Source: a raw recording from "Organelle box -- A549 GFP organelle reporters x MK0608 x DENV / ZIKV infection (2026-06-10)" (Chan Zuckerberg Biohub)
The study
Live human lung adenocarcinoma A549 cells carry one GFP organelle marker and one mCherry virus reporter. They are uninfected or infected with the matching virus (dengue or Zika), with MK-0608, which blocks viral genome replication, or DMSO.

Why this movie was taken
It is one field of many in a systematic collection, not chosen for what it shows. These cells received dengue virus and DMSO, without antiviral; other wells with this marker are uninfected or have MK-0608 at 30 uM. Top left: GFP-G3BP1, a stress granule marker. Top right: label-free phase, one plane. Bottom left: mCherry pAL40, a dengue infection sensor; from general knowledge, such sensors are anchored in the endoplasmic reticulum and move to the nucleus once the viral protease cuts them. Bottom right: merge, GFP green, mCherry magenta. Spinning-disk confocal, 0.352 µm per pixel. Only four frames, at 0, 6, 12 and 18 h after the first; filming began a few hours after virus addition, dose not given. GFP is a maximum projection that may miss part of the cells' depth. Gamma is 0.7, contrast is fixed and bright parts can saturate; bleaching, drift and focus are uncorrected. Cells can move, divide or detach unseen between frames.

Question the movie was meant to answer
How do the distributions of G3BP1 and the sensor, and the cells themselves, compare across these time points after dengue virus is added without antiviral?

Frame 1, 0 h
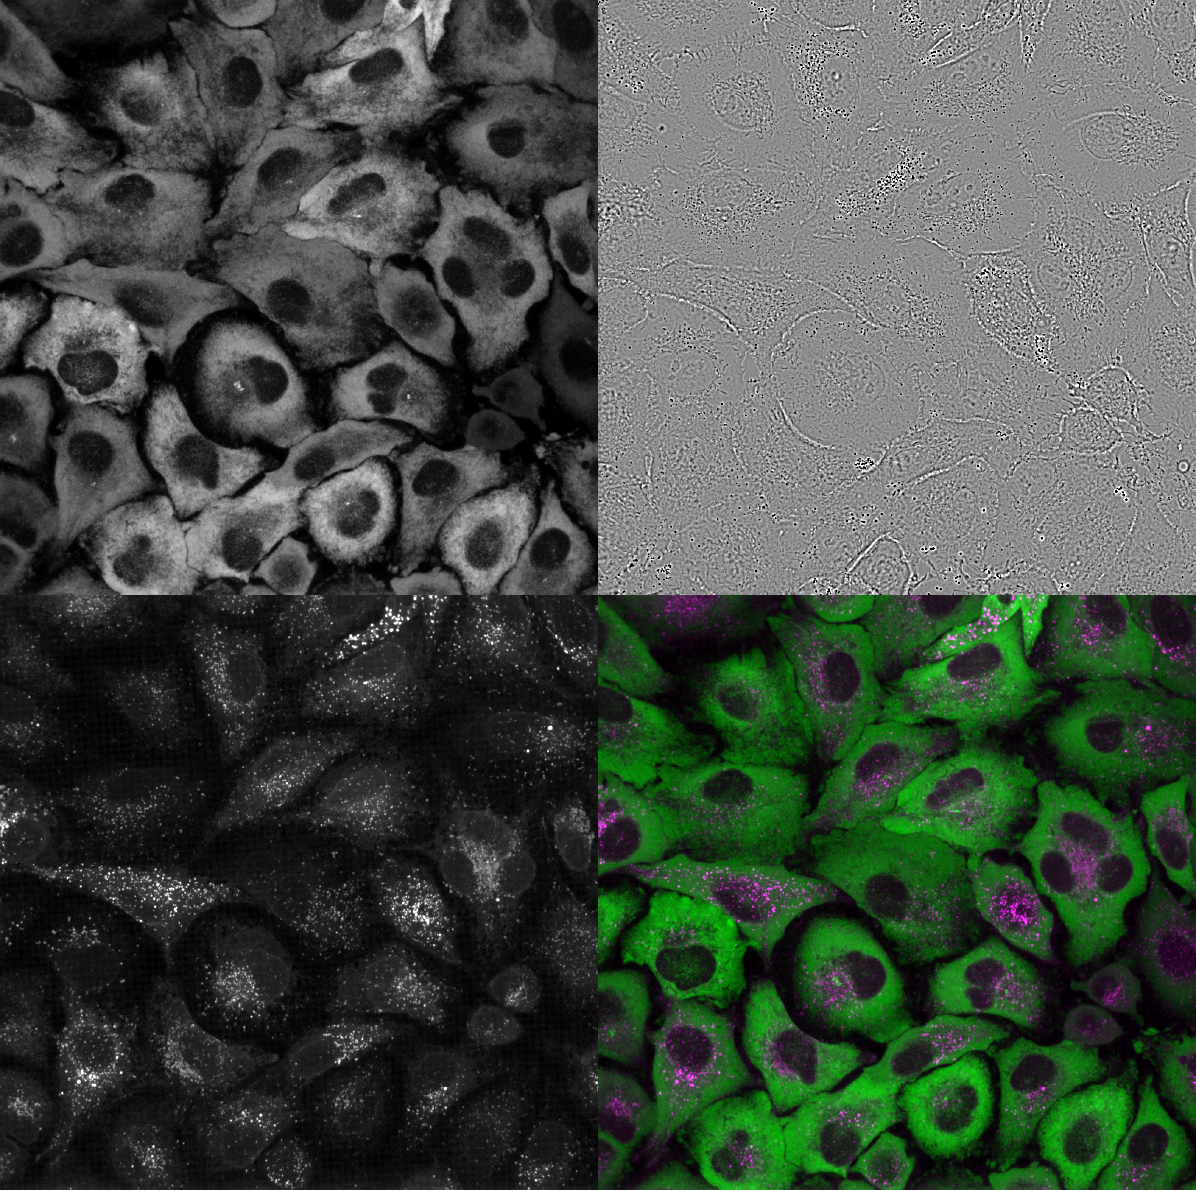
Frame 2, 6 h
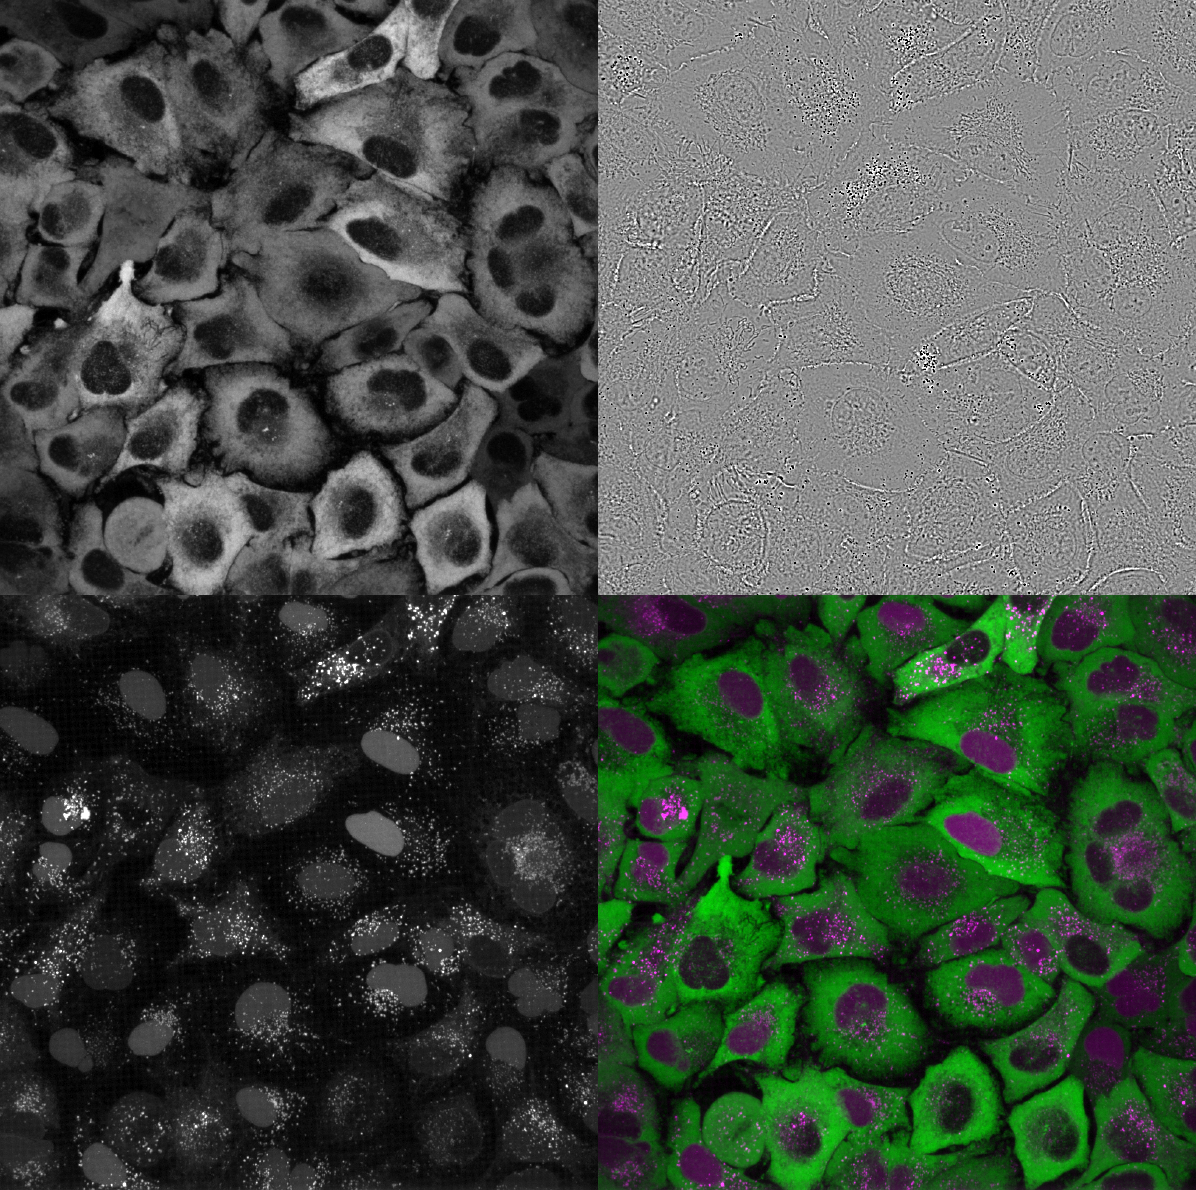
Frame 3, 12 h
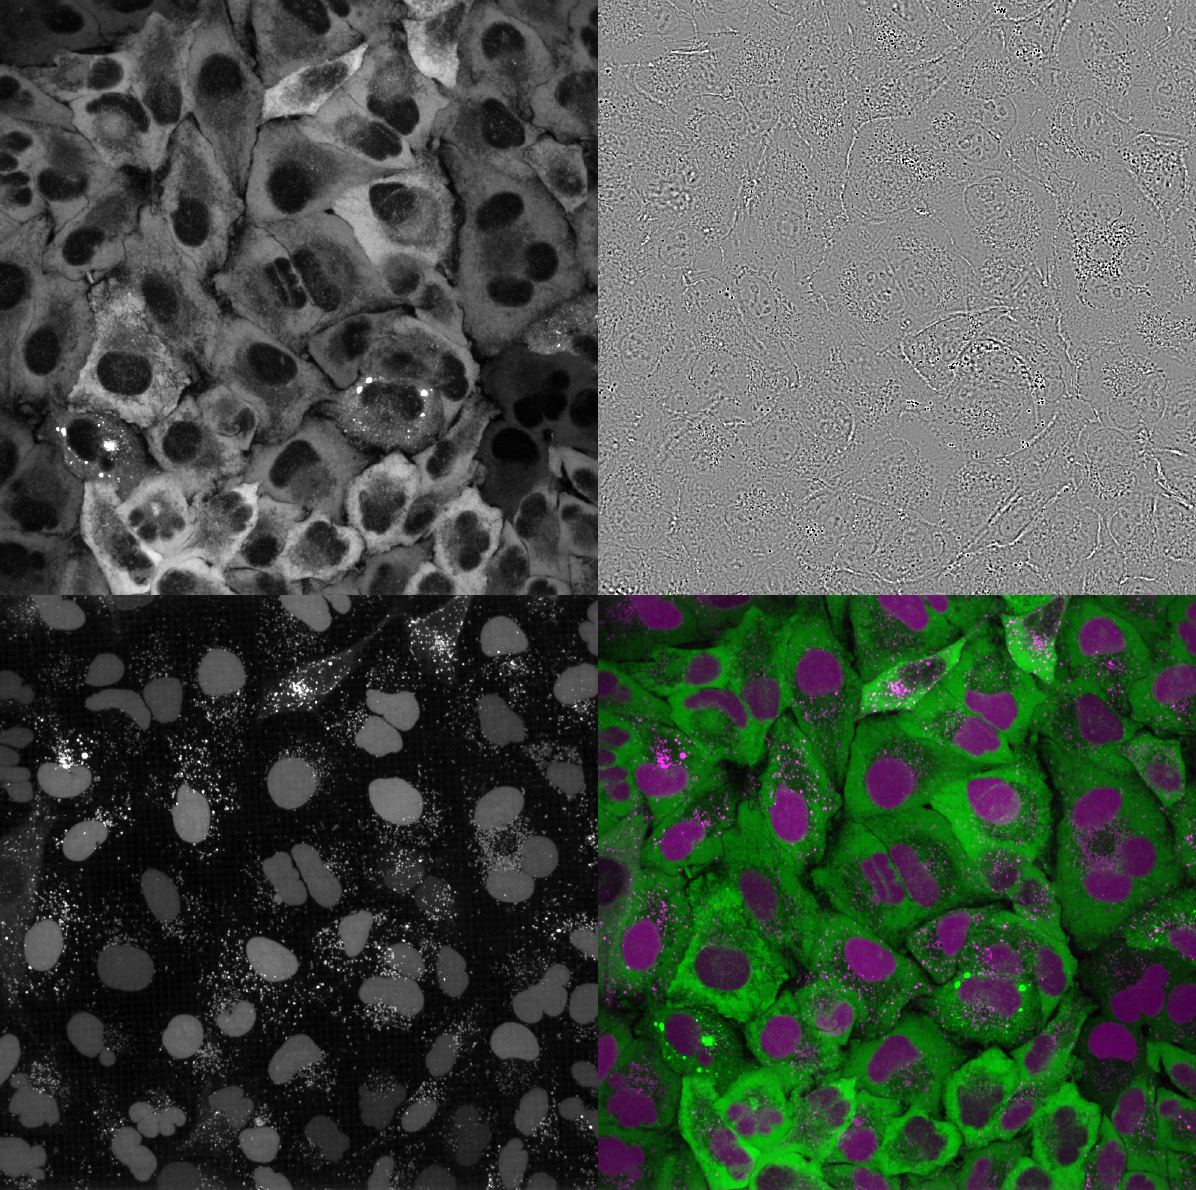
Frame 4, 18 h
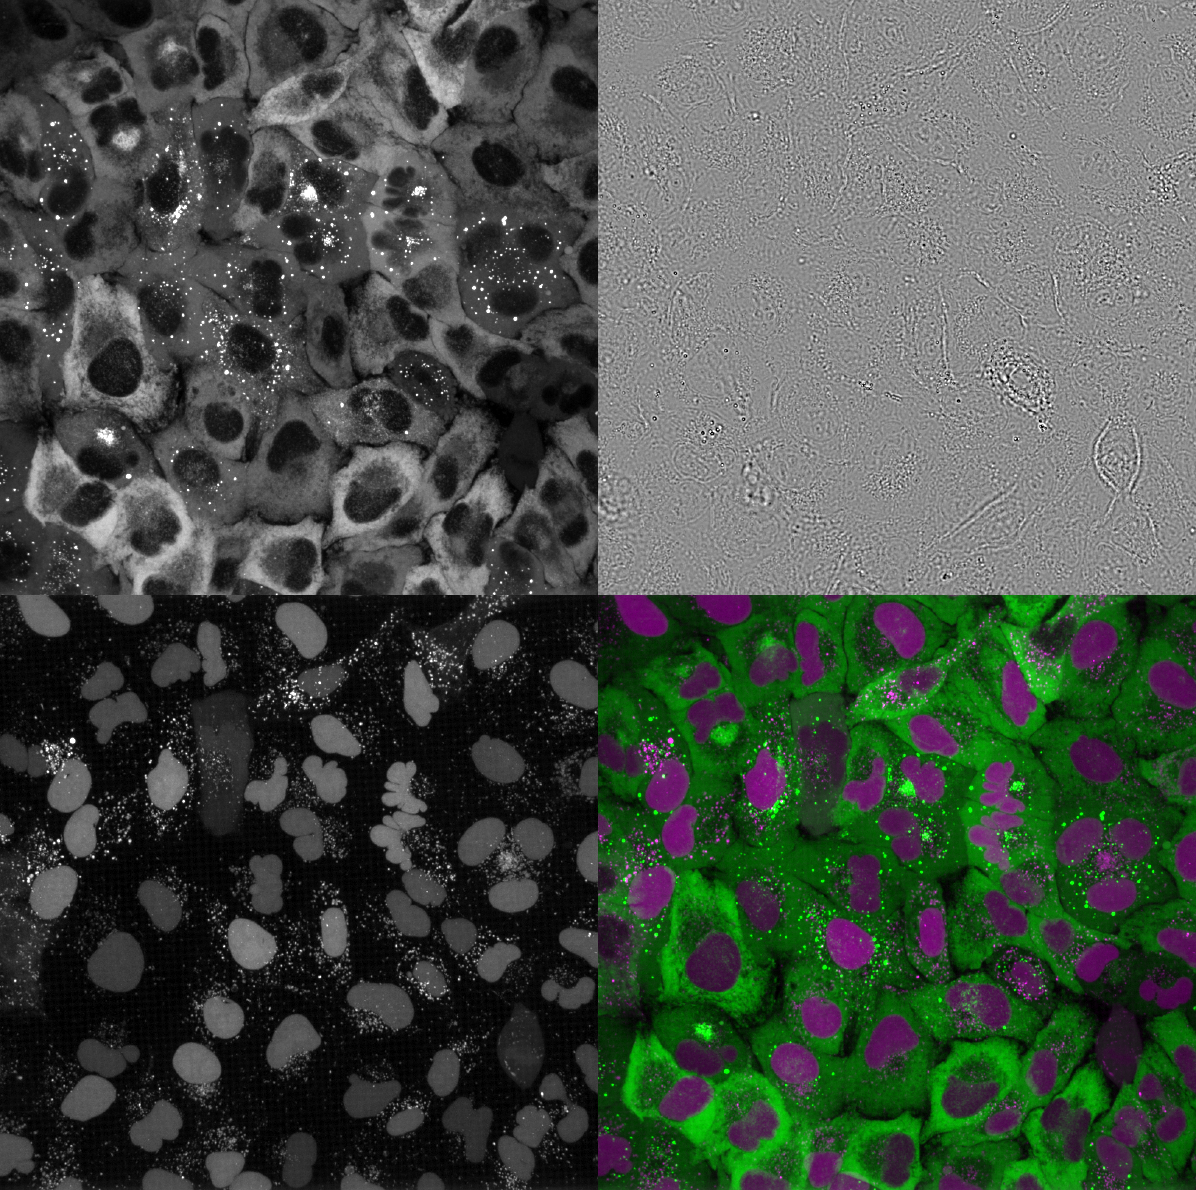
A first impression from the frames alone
G3BP1 condensation trails sensor cleavage by hours and then appears in many cells at once. Frames: many nuclei are mCherry-filled at 6 h and most at 12 h, but clear foci are present in only two cells (faint in a third) at 12 h and in more than ten at 18 h. Established: PKR can trigger stress granules through translation arrest, and flaviviruses often suppress them. Inference: a late threshold may be crossed, such as exposure of hidden viral RNA, loss of suppression, or a signal passed between neighbours. Six-hour sampling could also hide earlier, brief granules.

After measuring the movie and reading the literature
G3BP1 clumps follow dengue protease signal by hours
In one dengue-infected field of human lung cells, clumps of the stress protein G3BP1 went from two clear cells (plus a faint third) at 12 hours to more than ten at 18 hours, although most nuclei already showed viral protease activity at 12 hours; why is untested.

What could not be tested comes first. No cell was followed from nuclear filling to first focus, no marker of PKR, RNase L or double-stranded RNA is present, and all infected DMSO fields come from one well. The result is a population-level order of events; its cause is inferred.

That order is real in the main field. Most nuclei carry cleaved sensor by 12 h, yet two cells hold clear G3BP1 foci and a third faint ones; at 18 h more than ten do. Detected foci number 46, 33, 32 and 251, and nuclei with at least four foci 3, 2, 2 and 19, while filled nuclear area barely changes from 12 to 18 h.

It is not uniform. Late foci are visible in all three other dengue/DMSO fields, but only two of four fields show a large rise from 12 to 18 h. C3_6 has many foci at 12 h already and C3_3 stays at control level by detector. My detector scores up to six nuclei in frames without clear foci, so small counts rest on the eye. "At once" is not shown.

The one uninfected field has no wave. The one MK-0608 field has none either, but its sensor fills late, so late infection and reduced viral RNA are not separated. It also holds a giant cell with foci at 12 h, apparently gone at 18 h, without nuclear sensor: foci can be transient and need not follow protease activity.

Imaging: GFP is a maximum projection. It can stack foci from different depths, hide some outside its range, and saturate them, so counts per cell and sizes are approximate. The same projection and fixed contrast in the uninfected field give no wave, and bleed-through does not explain the C3 foci, so processing is unlikely to have made it. Six-hour sampling can hide brief foci.

Contact between neighbours is at chance in the main field; C3_5 shows an excess only with a threshold that miscounts bright cells. Sensor brightness gives mixed results.

Published work offers an explanation other than stress granules: A549 cells activate RNase L before PKR and form small round G3BP1-containing bodies, reported in dengue, with RNase L active in only some infected cells. Many foci look like these, but size does not discriminate and compact juxtanuclear aggregates do not fit. PKR granules remain a serious rival (abstract).

The record reports no result. Nearest known is PMC11234502; only the timing against a live protease sensor is left as new. PKR- and RNase L-knockout cells filmed every 10-15 min would decide.

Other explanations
1. PKR/eIF2alpha stress granules with a late threshold (first reader), about 30 %. For: p-eIF2alpha reported to peak at 24 h through PKR in dengue (abstract only). Against: A549 seldom form canonical granules after dsRNA. Untested here.

2. Brief granules missed by 6 h sampling: not excluded. The MK-0608 giant cell had foci at 12 h and apparently not at 18 h. A constant rate of brief foci would not give the rise in the main field; a rising rate or longer foci would. About 15 % as main cause.

3. Neighbour-to-neighbour signal, about 10 %. Against: main field at chance (p = 0.27 and 0.25). For: C3_5 shows excess contacts at the looser threshold (6 h p = 0.035, 12 h p = 0.0016, 18 h p = 0.012). That threshold wrongly scores bright-GFP cells, which are grouped; the stricter one gives p = 0.07 at 18 h. C3_6: 0.13 and 0.48, 0.33 and 0.58.

4. Culture, light or confluence stress: no wave in the uninfected field, which looks denser, but it is one field, and isolated foci occur without sensor filling. Under 10 %.

5. Projection, focus, saturation or bleed-through: under 5 % for the wave. Fusion: borders remain visible at high gain.

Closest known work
Nearest opened: PMC11234502, review: RLBs in dengue, Zika and West Nile infection; A549 activate RNase L before PKR; dengue does not inhibit G3BP1, and PKR activation can give stress granules. Same virus, cell line and protein. Left as new: only the population timing of G3BP1 foci against a live protease sensor, in one well.
PMC7008361 (opened): small spherical G3BP1 bodies dependent on RNase L; live imaging of A549 (PABPC1) and U-2 OS (GFP-G3BP1) after poly(I:C), RLBs at 261 min and, in RNase L-knockout cells, stress granules at 400 min on average. Transfected RNA, not dengue.
PMC8177694 (opened): dengue in A549 at 48 h; RNase L active in only some NS3-positive cells. Fixed, RNA readout.
PMC5225315 (opened): dengue represses translation, also in A549; no stress granules in infected Huh7, few oscillating ones in earlier work. Partly opposite, other cell line.
PMC10653888 (abstract only): PKR-dependent p-eIF2alpha peaks at 24 h.
PMC9640912 (abstract only): live reporter cleaved by dengue protease; G3BP1 not mentioned there.
PMC13497286 (opened): my search words for dengue, Zika and flavivirus had no match.

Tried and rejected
Bleed-through: not supported in C3; in the MK-0608 field at 12 h red at foci exceeds the ring (0.163 against 0.116), the giant cell having dense red puncta in the same region, so partial overlap there is not excluded.
Clustering: chance in main and C3_6; excess in C3_5 only with the unreliable threshold.
Sensor brightness of positive against negative nuclei: no difference at 18 h in main (p = 0.63), C3_5 (p = 1.0) and C3_6 (p = 0.17); positives dimmer at 12 h in C3_5 (p = 0.001) and C3_6 (p = 0.004), and nearly in main (p = 0.06) (inflated by bright-GFP cells). With the stricter detector C3_5 positives are brighter at 18 h (0.233 against 0.136, untested). No conclusion.
Focus size: does not separate RLBs from stress granules.
Fixed-contrast detector: over-counts bright-GFP cells; the normalised one misses some 12 h foci and still scores up to 6 nuclei in frames without clear foci.
Automatic nuclear counts in controls include cytoplasmic sensor.

